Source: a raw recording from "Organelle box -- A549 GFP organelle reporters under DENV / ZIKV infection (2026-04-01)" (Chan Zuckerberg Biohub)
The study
Live human A549 lung adenocarcinoma cells, each well carrying one GFP-tagged organelle marker (SEC61B, TOMM20, EEA1 or CLTA), were imaged in 3D every 6 h on a spinning-disk confocal, uninfected or after Dengue or Zika virus was added.

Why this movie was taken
It is one of 18 Dengue fields with the SEC61B marker (endoplasmic reticulum), from well A4; Zika and uninfected fields serve for comparison. Nobody chose it for what it shows. Left panel: GFP-SEC61B, but GFP was not recorded in any of the four frames, so this panel is empty and says nothing about the reticulum. Right panel: label-free phase, one plane, reconstructed from brightfield. Frames are at 0, 6, 12 and 18 h after the first; filming began a few hours after virus was added, exact delay and dose not given. Scale 0.352 µm per pixel. No channel reports which cells are infected. Cells can move, divide or detach unseen between frames. Drift and focus are not corrected, and fields of one well may overlap. The archive's predicted nucleus and membrane channels are not shown.

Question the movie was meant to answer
Do the shape, number, arrangement or internal texture of cells in a Dengue-exposed well change over 18 h, as far as phase alone can show?

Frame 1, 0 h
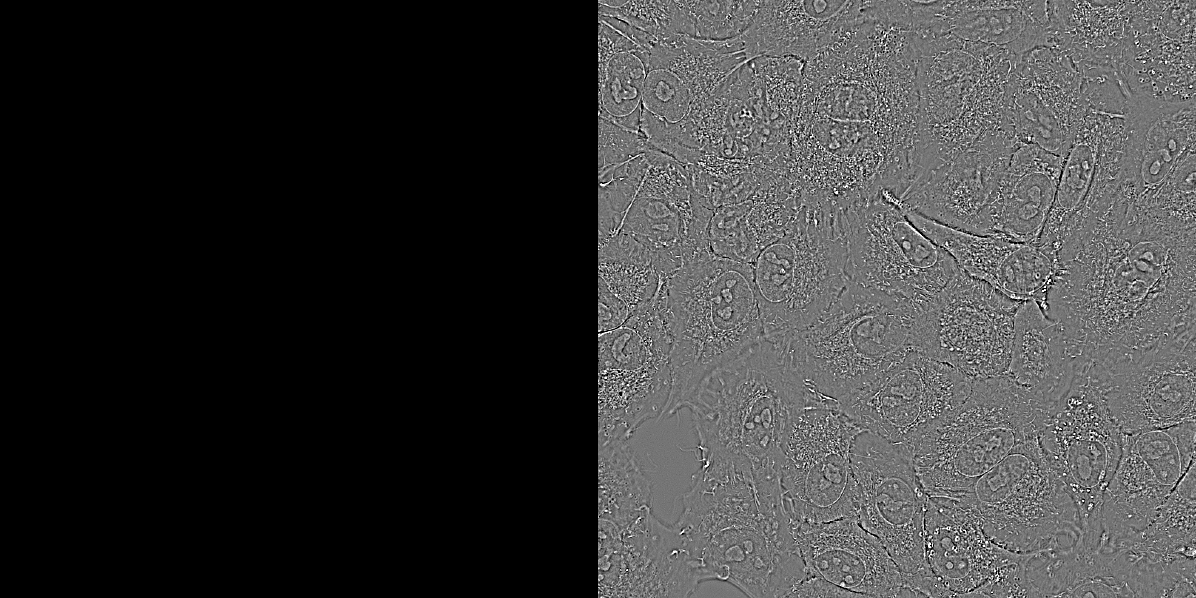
These A549 cells form a flat epithelial sheet in which each cell makes and folds membrane and secreted proteins in an ER reaching outward from the nuclear envelope. Dengue depends on that organelle. In other work, the virus enters by endocytosis and its RNA is released from acidified endosomes. Ribosomes then translate it at the ER with help from the SEC61 channel (PMC9609550), and it is copied in ER invaginations 80–90 nm wide (PMC8041242), too small for phase to resolve. The experiment can therefore probe only later, coarser consequences here: rounding, detachment, vacuoles or rearranged cytoplasm.

For now the sheet is nearly confluent and mostly well spread, with one cell-free gap of roughly 600–800 µm² bordered by thin protrusions and retraction fibres, and the rim of a second bare patch at the edge of the field. Most nuclei are smooth ovals with distinct nucleoli, the sites of ribosome production, and granular cytoplasm, probably mitochondria, lysosomes and lipid droplets, gathers around them. The cells already differ. A narrow, sharply edged cell is squeezed among its neighbours, probably thicker or partly retracted; another holds ring-like vesicles beside its nucleus; a few have lobed or apparently paired nuclei. A549 cultures can show all of these without virus, so none identifies infection. I see no widespread rounding or loss, making this a largely intact baseline, although virus entry may already have occurred.

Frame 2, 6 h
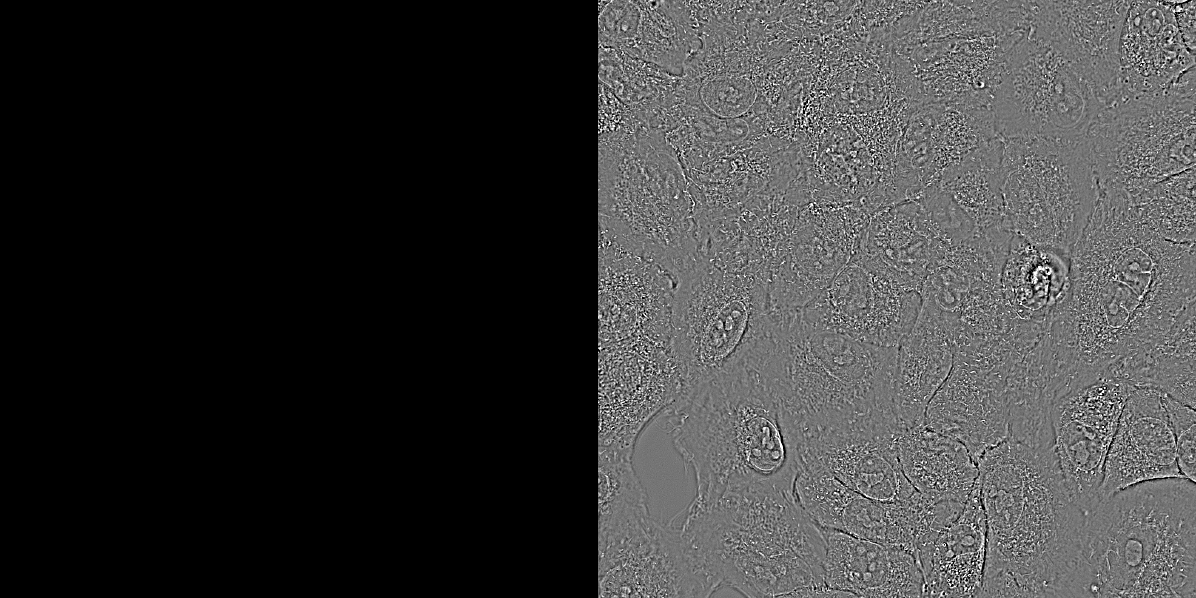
The sheet stays largely intact while its cells rearrange, and one cell has probably lost its spread shape. The narrow, sharply edged cell is gone, and a compact round cell with coarse, high-contrast contents, a little over 20 µm across, sits where its nucleus lay. It is probably the same cell, its long process withdrawn as adhesions released and cortical actomyosin contracted, although 6 h between frames leaves identity open. Mitotic rounding and early death both fit: I see neither a clear metaphase plate nor definite blebs. Because this cell already looked partly retracted, Dengue need not be the cause. Neighbours now cover the ground it vacated, as spreading epithelial cells do.

Next to it, the cell with a lobed nucleus is still there, and the bright lines between the lobes are now easier to see. They could be deep envelope folds, or the touching envelopes of two nuclei in one cell; either way the arrangement has probably lasted 6 h. The vesicle-rich cell survives, its granules still packed beside the nucleus. The gap keeps about its original area but has smoother edges, perhaps under actin tension, so its borders have not yet advanced. One rounded cell is no evidence of widespread cytopathic effect.

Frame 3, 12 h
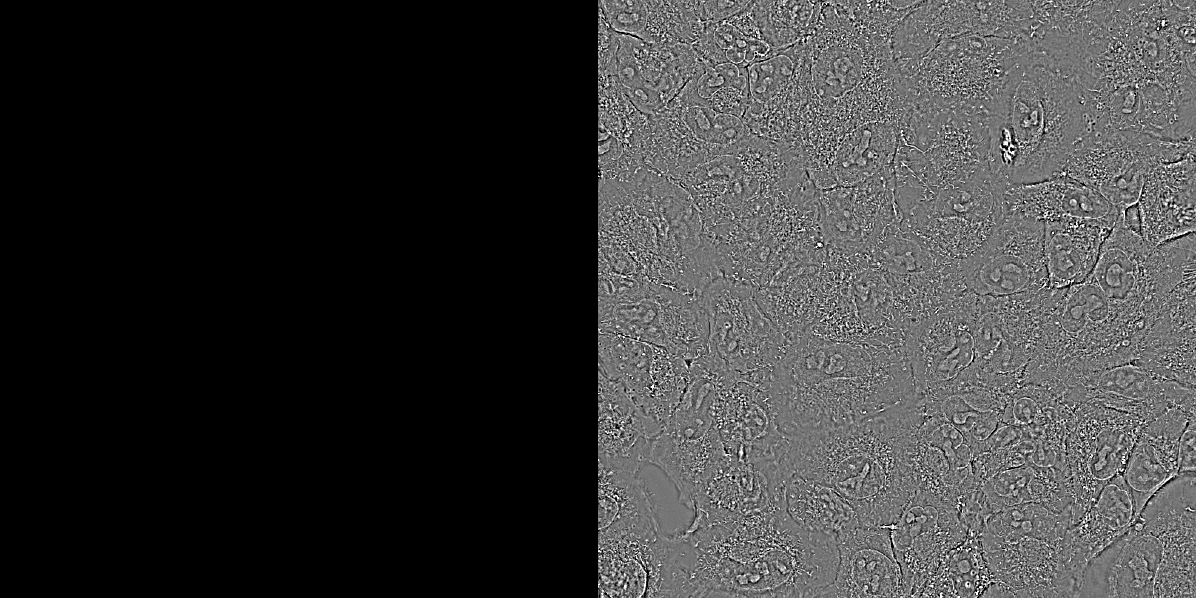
The sheet becomes denser and covers most of its gap: bare ground falls from roughly 600–800 µm² to about 150–200 µm² in these 6 h, as cells advance from the edges. Visible nuclei, roughly 40 at 0 h, now number about 60 and are tightly grouped in places. Division probably contributes, since A549 cells double in roughly a day, but I see no clear mitotic figure, and migration or a changed focal plane could add to the count. Focus could also explain why the nucleoli now look larger and more elongated.

The rounded cell is gone. Two adjacent, sharply edged cells with intact nuclei occupy its place; they could be its daughters, or it may have respread, or detached and been replaced. A dense clump beside an oval nucleus nearby could be dead-cell debris, on or inside that cell, but its origin is unknown. The cell with the lobed nucleus can probably still be followed: an oval nucleus pressed against a notched one lies about 10 µm from its place, in the same order as the lobes, so the cell is probably binucleate. Other deeply notched nuclei, one curved around a round granular mass, and a cluster of small ones suggest abnormal division or envelope folding, both common in cancer lines. A sheet that stays cohesive and covers bare ground argues against widespread Dengue-induced death, not against infection.

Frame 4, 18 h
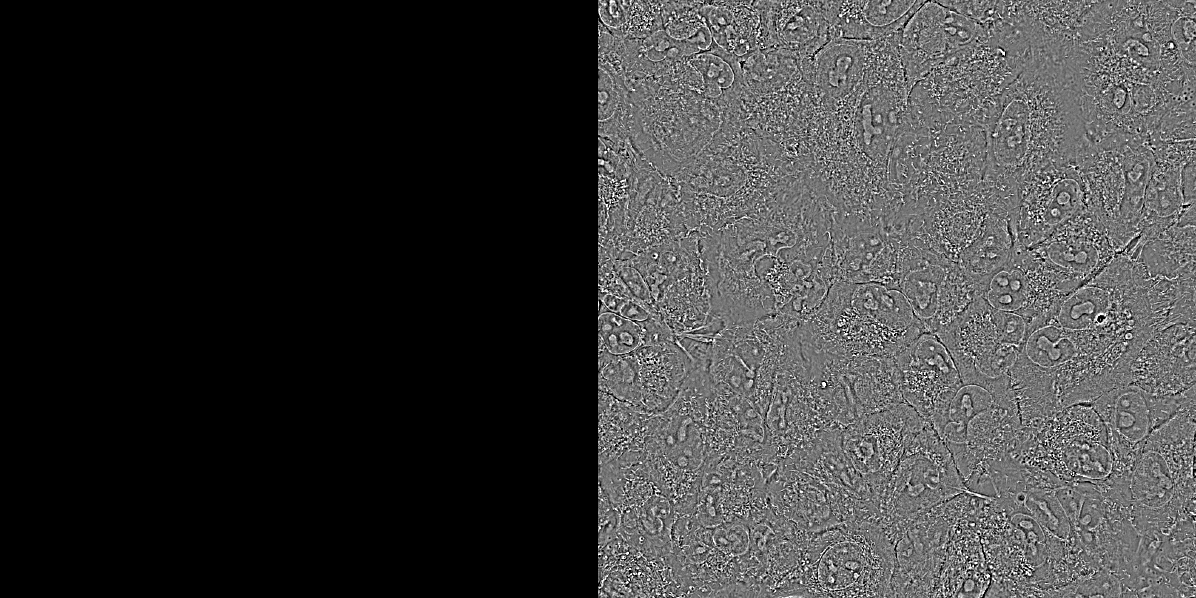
The sheet stays adherent and finishes covering its gap: no bare ground remains where about 150–200 µm² was exposed at 12 h, probably because neighbours at a free edge extend lamellipodia and pull forward. The field itself hardly drifts in this interval, so the gap has not simply moved out of view. Trackable nuclei elsewhere move in different directions, so cell migration reshapes the layout. The notched nucleus and its oval neighbour have travelled together about 14–18 µm, which supports one binucleate cell; the notch has lasted at least 6 h and probably longer.

The dense clump has left its 12 h position, which fits detached or displaced debris. A smaller dense body now lies beside the oval nucleus of that pair, probably unrelated.

One large nucleus curves around a rounded granular mass; a deeply clefted nucleus lay in about the same place at 12 h, so the shape may not be new. In other work, Zika and, more slowly, Dengue gather ER into a compartment beside the nucleus, and the Zika compartment typically bends the nucleus into a bean; mature Dengue compartments appeared at 48 h (PMC8699624). A Golgi–centrosome region or overlapping cell fits as well, and uninfected cells of this experiment also show nuclei curved around granular cytoplasm at this time. Over 18 h, phase shows ongoing rearrangement without mass rounding or loss; Dengue infection remains neither shown nor excluded.

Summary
A549 cells hold a flat sheet by adhering to one another and to the substrate, and their actin-driven edges let them change neighbours and cover bare ground. Dengue would use their ER to translate and copy its genome, but this movie has no ER or virus signal. At 0 h the sheet was nearly confluent, with one main gap and a narrow, sharply edged cell. By 6 h a compact round cell, probably the same one, lay near its nucleus, either entering mitosis or dying; by 12 h two adjacent, sharply edged cells filled that place, possibly its daughters. The gap kept its area of roughly 600–800 µm² until 6 h, shrank to about 150–200 µm² by 12 h and was covered by 18 h, probably by cells advancing from its edges. Visible nuclei rose from about 40 at 0 h to about 60 at 12 h, which fits division, migration or changed focus; no mitotic figure was clear. Most visible cells stayed spread, with intact nuclear outlines, throughout.

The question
Partly. Cell arrangement clearly changes: neighbours shift between all frames, and the gap closes mainly between 6 and 12 h. Shape changes strikingly in one cell, between 0 and 6 h, without widespread rounding. Number probably rises by 12 h, but focus, overlap and movement across the field edges prevent a firm count. Internal texture changes least certainly: nucleoli look larger at 12 and 18 h, and some nuclei curve around granular masses at 12 and 18 h, although granular cells were present at 0 h. Two uninfected fields of the same experiment also gain cover over 18 h, and one shows bar-shaped nucleoli, lobed nuclei and nuclei curved around granular cytoplasm at 18 h. These features therefore do not distinguish a Dengue well by themselves, and no change here can be assigned to Dengue without an infection marker and counts over more fields. Large clear vacuoles, seen in a few cells of another field of this well, are not obvious here. Absence of mass death does not exclude infection.

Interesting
1. Nucleoli appear fewer, larger and often bar-shaped at 12 and 18 h. They may be fusing or altering ribosome production; Dengue NS5 and capsid enter nuclei in other work (PMC11926096). Confidence in a viral cause is low, because focus varies and an uninfected field shows bar-shaped nucleoli at 18 h. Test: measure nucleoli through whole z-stacks in infected and control wells, with fibrillarin and viral antigen staining.

2. At 18 h one large nucleus curves around a granular mass, and a clefted nucleus lay in about the same place at 12 h. This could be a Dengue replication compartment, a Golgi–centrosome region or an overlapping cell. In other work mature Dengue compartments appeared at 48 h, later than Zika's (PMC8699624), and uninfected cells here have similar nuclei, so a viral cause is not favoured. Test: stain for double-stranded RNA, NS3, Golgi and centrosome, then use correlative electron microscopy.

3. Lobed, notched or paired nuclei recur. One pair, an oval nucleus against a notched one, can probably be followed from 0 to 18 h in a single binucleate cell, so this arrangement predates any late effect of infection. Failed cytokinesis or envelope folding may explain such nuclei; their presence is fairly certain, a viral link is not, since uninfected cells show them too. Test: track histone- and membrane-labelled cells every few minutes in infected and control wells.

